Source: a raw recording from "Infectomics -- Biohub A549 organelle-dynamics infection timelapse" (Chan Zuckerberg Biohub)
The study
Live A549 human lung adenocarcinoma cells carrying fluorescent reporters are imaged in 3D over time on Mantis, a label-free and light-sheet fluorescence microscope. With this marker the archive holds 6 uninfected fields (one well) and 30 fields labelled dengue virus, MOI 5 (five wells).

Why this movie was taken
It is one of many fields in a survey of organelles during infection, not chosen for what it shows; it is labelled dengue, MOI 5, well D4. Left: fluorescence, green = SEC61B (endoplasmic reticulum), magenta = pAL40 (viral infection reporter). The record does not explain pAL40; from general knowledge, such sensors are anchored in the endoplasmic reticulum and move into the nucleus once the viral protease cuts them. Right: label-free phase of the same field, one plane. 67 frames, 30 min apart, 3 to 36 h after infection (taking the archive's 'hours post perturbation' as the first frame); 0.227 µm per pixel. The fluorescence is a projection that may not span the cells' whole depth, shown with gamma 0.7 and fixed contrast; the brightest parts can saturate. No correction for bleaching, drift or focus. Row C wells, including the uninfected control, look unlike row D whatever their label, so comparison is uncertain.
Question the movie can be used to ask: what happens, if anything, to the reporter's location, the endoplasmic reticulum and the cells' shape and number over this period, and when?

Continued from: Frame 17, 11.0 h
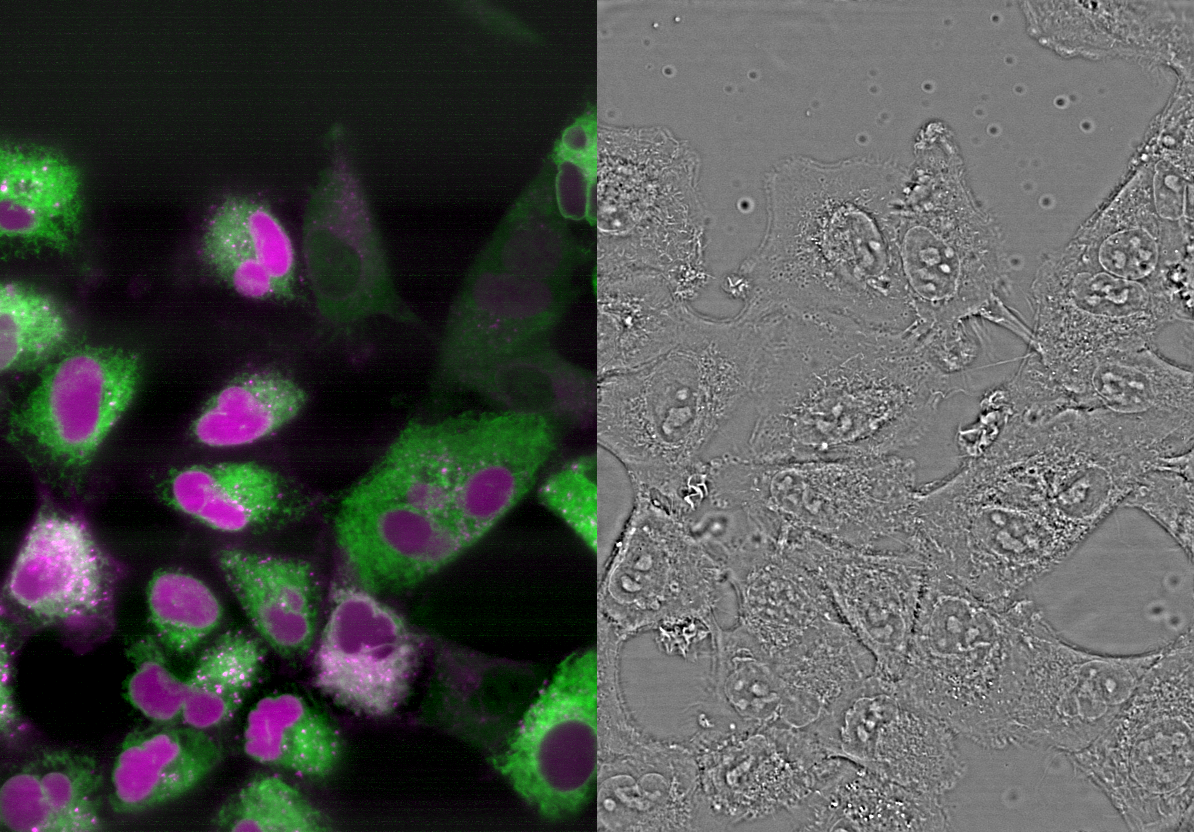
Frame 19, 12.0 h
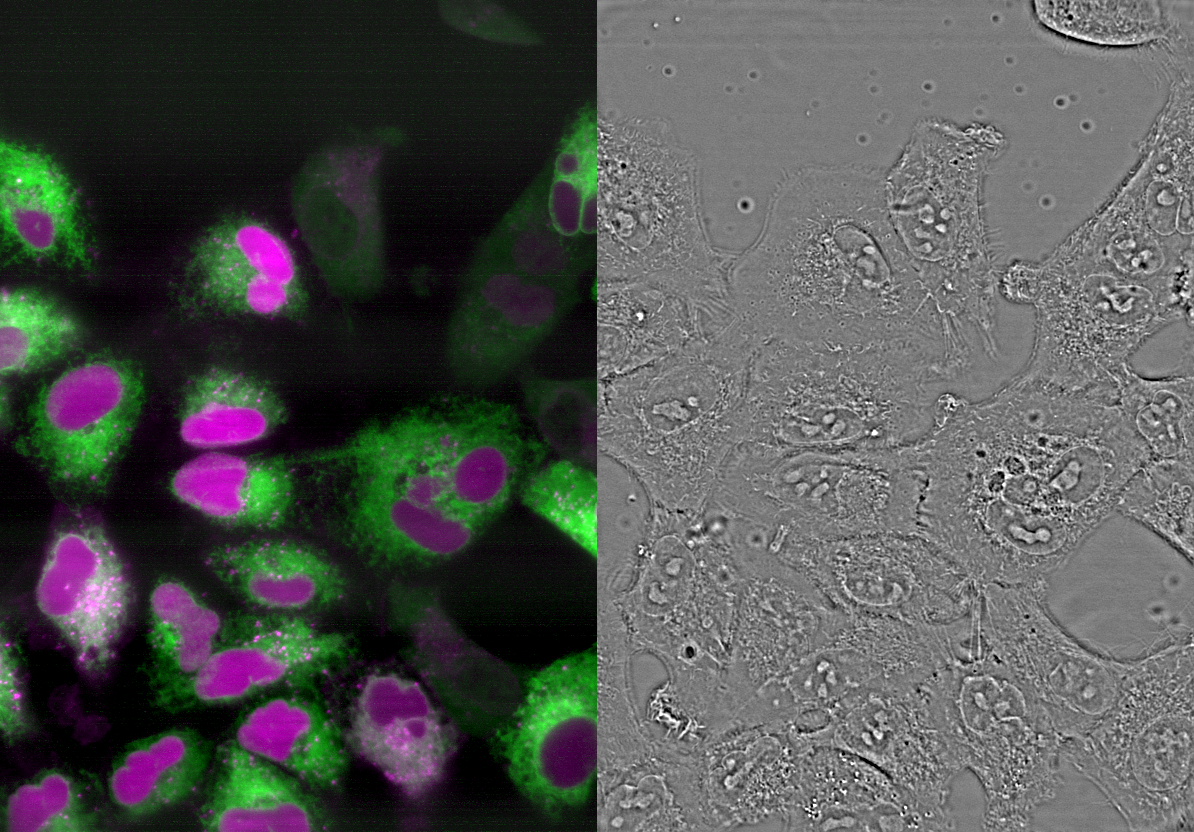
The move of pAL40 into nuclei continues, with about 60% of the reporter signal nuclear by 12 h. Most nuclei now outshine their ER, which is left carrying SEC61B and scattered pAL40 puncta. The exceptions are two cells with pAL40-rich ER and the dim daughters of the 8 h division. Of the first two, the left-hand one shows its nucleus more clearly, perhaps because overlying ER shifted; the other's nucleus stays comparatively dim.

The cells also migrate and take up fluid. Beside the large SEC61B-bright cell, a ruffle present at 11 h has shrunk by 11.5 h, when a dark, probably fluid-filled vacuole lies near that margin, with a matching hole in the ER. By 12 h several vacuoles sit closer to its nuclear lobes, as expected if macropinosomes travel inward, though infection-linked vacuolation cannot be excluded. Its ER edge becomes more ragged, with a strand running toward its neighbours.

The upper dim cell broadens behind its ruffled front and detaches from the right-hand cells, keeping only trailing fibres. The cell cut off at the upper right rounds into a smooth dome by 12 h, possibly entering mitosis. Recently divided cells retain strong nuclear pAL40 while their nuclei unfold or bend.

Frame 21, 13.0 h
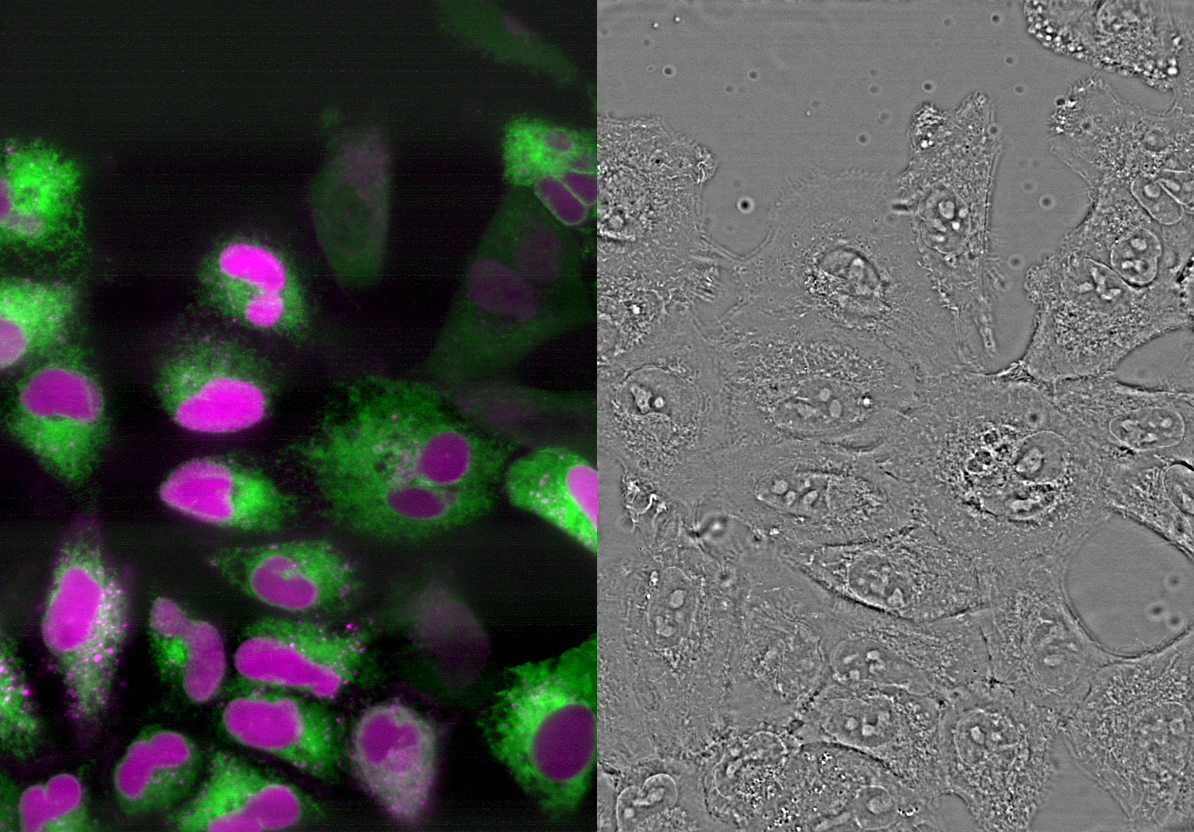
The field is now mostly converted, with about two thirds of the pAL40 signal in nuclei, and one of the two laggards with pAL40-rich ER begins to follow. In the left-hand cell, reporter over the ER weakens stepwise through 12.5 h while its nucleus becomes more evenly and strongly filled; by 13 h its ER looks more purely SEC61B-positive, with pAL40 standing out as scattered puncta. Viral protease freeing the reporter would do this, although the cell also stretches into a spindle, which spreads and thins the ER. The other such cell keeps pAL40 on its ER and a comparatively dim nucleus. Cells therefore differ by hours, as they would if infection or protease build-up started at different times.

The domed cell at the upper right was probably dividing: it is smaller and more contracted at 12.5 h, then flat again with a beaded margin and a visible nucleus at 13 h, although the field edge hides any sister.

The large SEC61B-bright cell withdraws its strand and becomes more compact, with its vacuoles still beside the nucleus. Elsewhere cells spread into the lower-left gaps. ER is still reticular at the cell edges, but several cells gather SEC61B more densely on one side of the nucleus.

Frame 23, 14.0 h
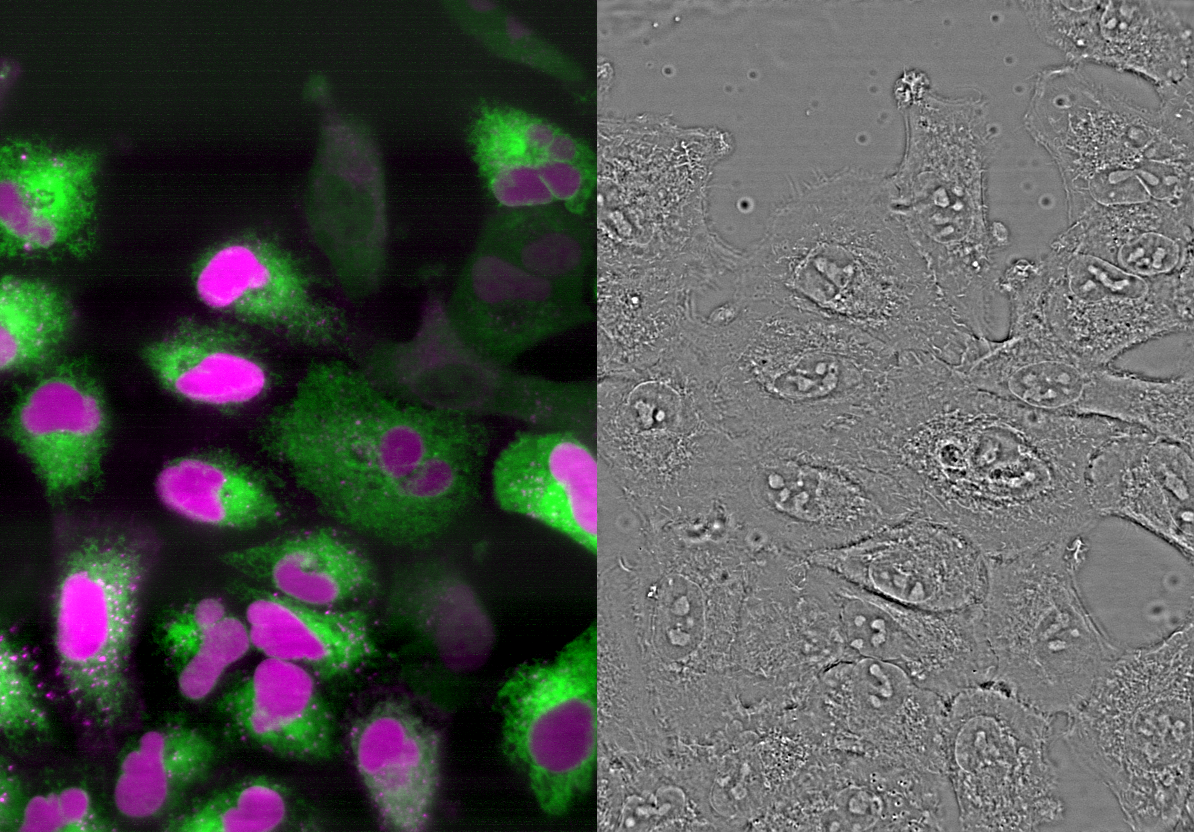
The late shift of pAL40 in the left-hand cell becomes unmistakable. Its nucleus brightens at 13.5 h and again by 14 h, when it is the cell's dominant signal, leaving SEC61B-positive ER dotted with pAL40 puncta. The cell broadens meanwhile, so the stretching I offered at 13 h explains this less well. The other laggard, near the bottom, now follows: its nucleus becomes brighter and more distinct while its ER still carries reporter. Neither cell passed through mitosis here, so protease release is plausible, though a narrower nucleus or a depth change could contribute. Their neighbours changed earlier and now simply hold bright nuclei over reporter-poor ER; the dim daughters still keep dark nuclei.

The large SEC61B-bright cell's vacuoles reduce to mainly one by 14 h, and the ER hole sharp at 13.5 h has largely closed, fitting macropinosomes that fuse or shrink rather than progressive vacuolation. The upper dim cell narrows its front to a ruffled stalk. Peripheral ER stays reticular, while SEC61B forms dense patches beside several nuclei.

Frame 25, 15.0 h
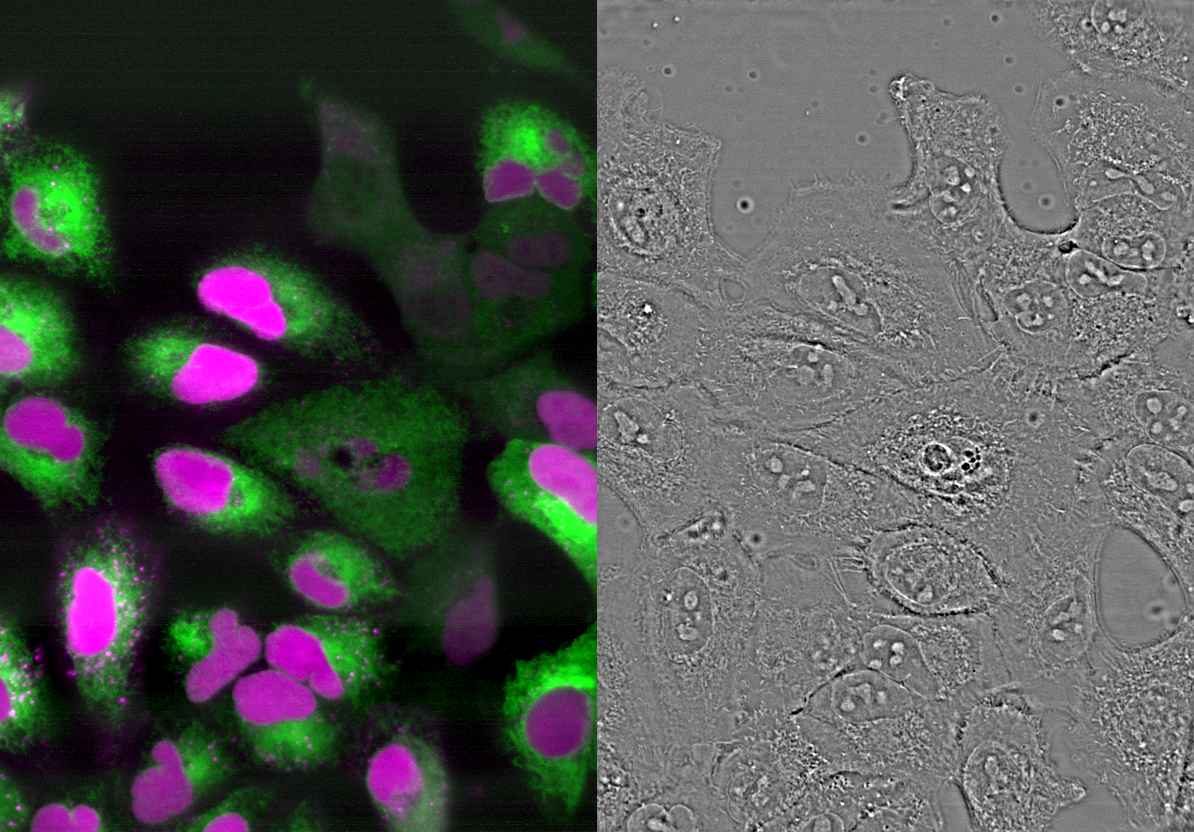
The last conspicuous laggard converts, bringing about three quarters of the field's pAL40 signal into nuclei. In the cell near the bottom, the nucleus brightens at 14.5 h and again by 15 h, while reporter over its ER fades and leaves more purely SEC61B signal. The left-hand cell keeps its intensely filled nucleus, with pAL40 puncta standing out against its ER. Neither divides, so viral protease cutting the ER-anchored reporter is increasingly plausible, although the bottom cell's narrowing nucleus could also concentrate signal. Brightness can no longer rank the strongest nuclei because some are saturated. The two dim daughters still hold pAL40 outside the nucleus.

The large central cell regains several vacuoles by 15 h, matching ER holes that press into its nuclear lobes. This weakens my 14 h view that its vacuoles were simply resolving; renewed macropinocytosis or persistent vacuolation both fit.

The upper dim cell broadens and re-contacts its dim neighbour by 14.5 h, keeping a curved edge between them. ER stays reticular peripherally, with dense SEC61B beside several nuclei.

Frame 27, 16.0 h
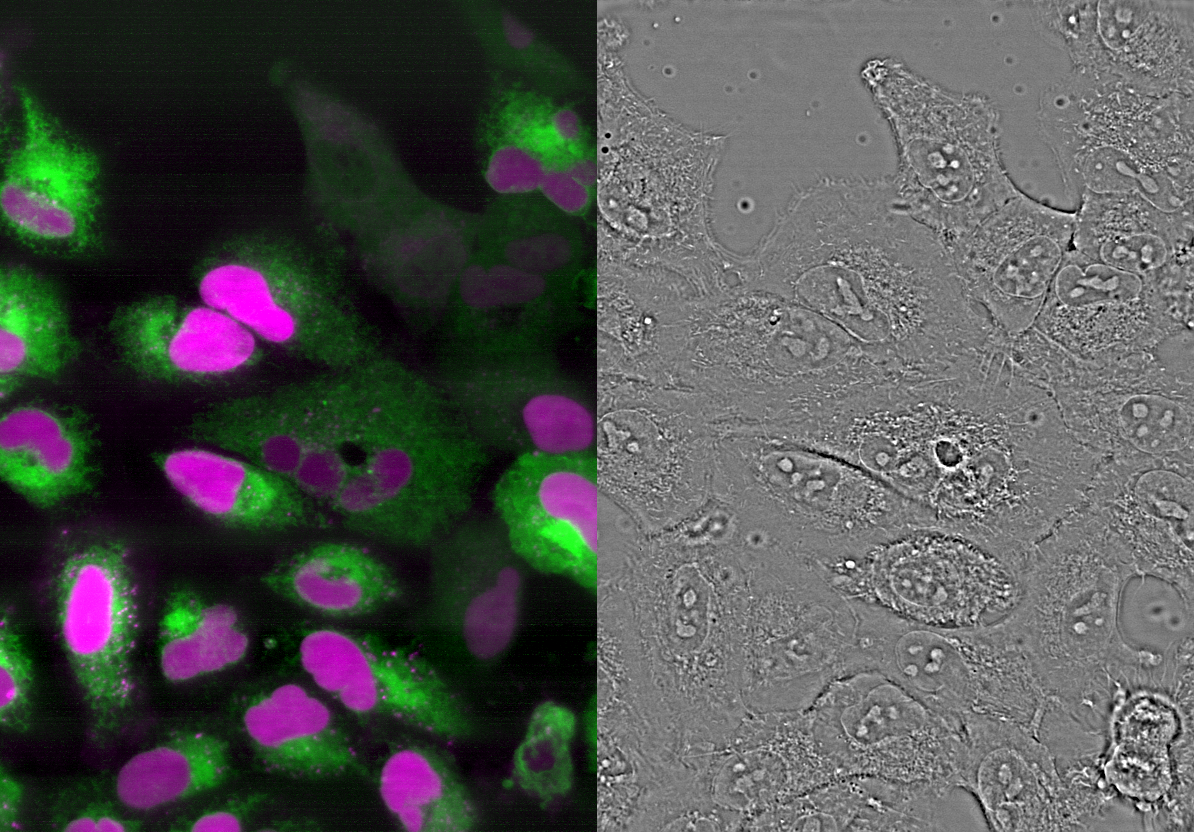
A SEC61B-bright cell at the lower right abruptly rounds up, and mitosis is the likeliest reason. At 15 h it is spread around a large, smooth nucleus; by 15.5 h it has contracted into a teardrop, the nuclear outline has gone and patchy ER surrounds several gaps. By 16 h it is a small, blebbing body, two-lobed in phase, which suggests cytokinesis. Its speed matches earlier divisions here, but SEC61B is weaker and daughter nuclei are not resolved, so death remains possible until the cell respreads or breaks up.

The bottom cell keeps a strongly pAL40-filled nucleus beside mostly SEC61B-positive ER, and the left-hand cell also stays nuclear. This is now the state of nearly every cell, so there is little ER-bound reporter left to move; a cell still entering mitosis shows that conversion has not stopped the cycle. In the dim pair, the lower cell's nucleus is just beginning to match its ER, while the upper one's stays dark.

The large central cell spreads, and its vacuoles reduce mainly to one, again favouring fusion or shrinkage. Its nuclear lobes separate more clearly, probably partly because less ER overlies them. Peripheral ER remains reticular, with dense SEC61B beside several nuclei.

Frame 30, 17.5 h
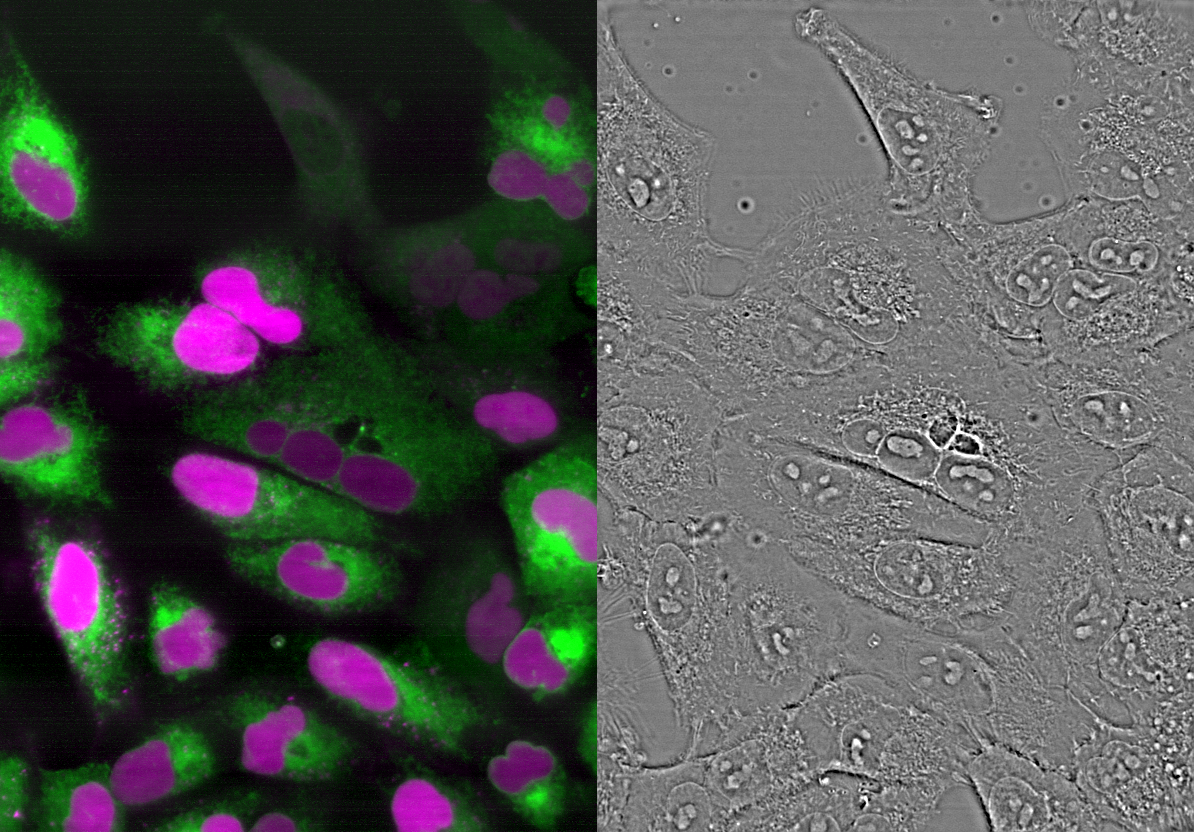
The compact cell at the lower right has completed mitosis, settling the doubt I left at 16 h. By 16.5 h two daughters lie apart and are respreading, their new nuclei already holding diffuse pAL40. Both nuclei enlarge by 17.5 h, with SEC61B outlining lobed envelopes; as in earlier divisions, nuclear import of a pre-existing pool explains this without fresh protease activity.

Conversion of pAL40 is nearly complete, with about four fifths of its signal in nuclei. The lower dim cell now joins: its nucleus brightens by about half from 16 to 17.5 h without a division, while the upper dim cell, probably its sister from the 8 h mitosis, keeps a dark nucleus. Sisters born together should share the same leaked pool, so this contrast favours a change within one cell, such as infection taking hold.

The large central cell's folded right-hand lobes become one broad oval by 17.5 h, probably as the nucleus rotates or pressure from the vacuoles eases. Its main vacuole gives way to two, separated by a SEC61B-bright strand, so fusion or shrinkage alone no longer fits; fission or new uptake is possible.

The cell below it flattens from a compact, ruffled shape. The upper dim cell narrows and gains a second ruffle at its side.

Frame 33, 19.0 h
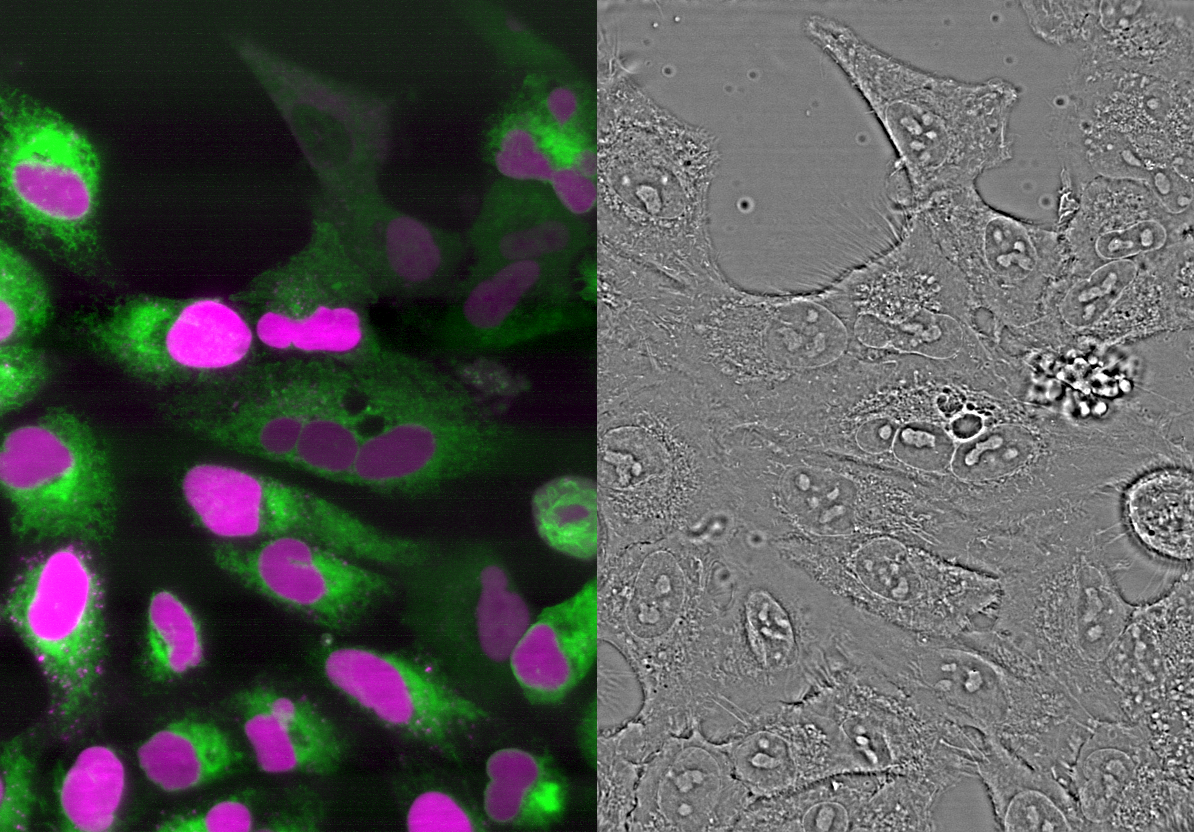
One A549 cell dies abruptly, the first clear death in this field. The cell beside the large central cell keeps a smooth, pAL40-filled nucleus through 18.5 h, but by 19 h it is a cluster of phase-dense blebs with only faint fluorescent remnants. Such fragmentation suggests apoptosis; the reporter probably leaked out, was degraded or was lifted outside the projection. Dengue could be responsible: the cell was in the converted state, with its reporter in the nucleus. But so are nearly all its living neighbours, and one death does not establish a cause.

The lower dim cell completes a late ER-to-nucleus shift. Its nucleus is a clear pAL40-filled oval by 18 h and about twice as bright at 19 h as at 16 h, while its ER fades; the upper dim cell still keeps reporter outside a dark nucleus.

The SEC61B-bright cell at the right edge is probably entering mitosis. Its pAL40-filled nucleus disperses by 18.5 h as it contracts, and by 19 h it is a smooth dome with ER surrounding a central gap, probably the chromosomes.

The strong pAL40 pair's lamella retracts, leaving a concave, fibre-fringed edge as their nuclei separate. The left-hand cell's nucleus briefly looks divided by overlying ER or a fold at 18 h, then whole again.

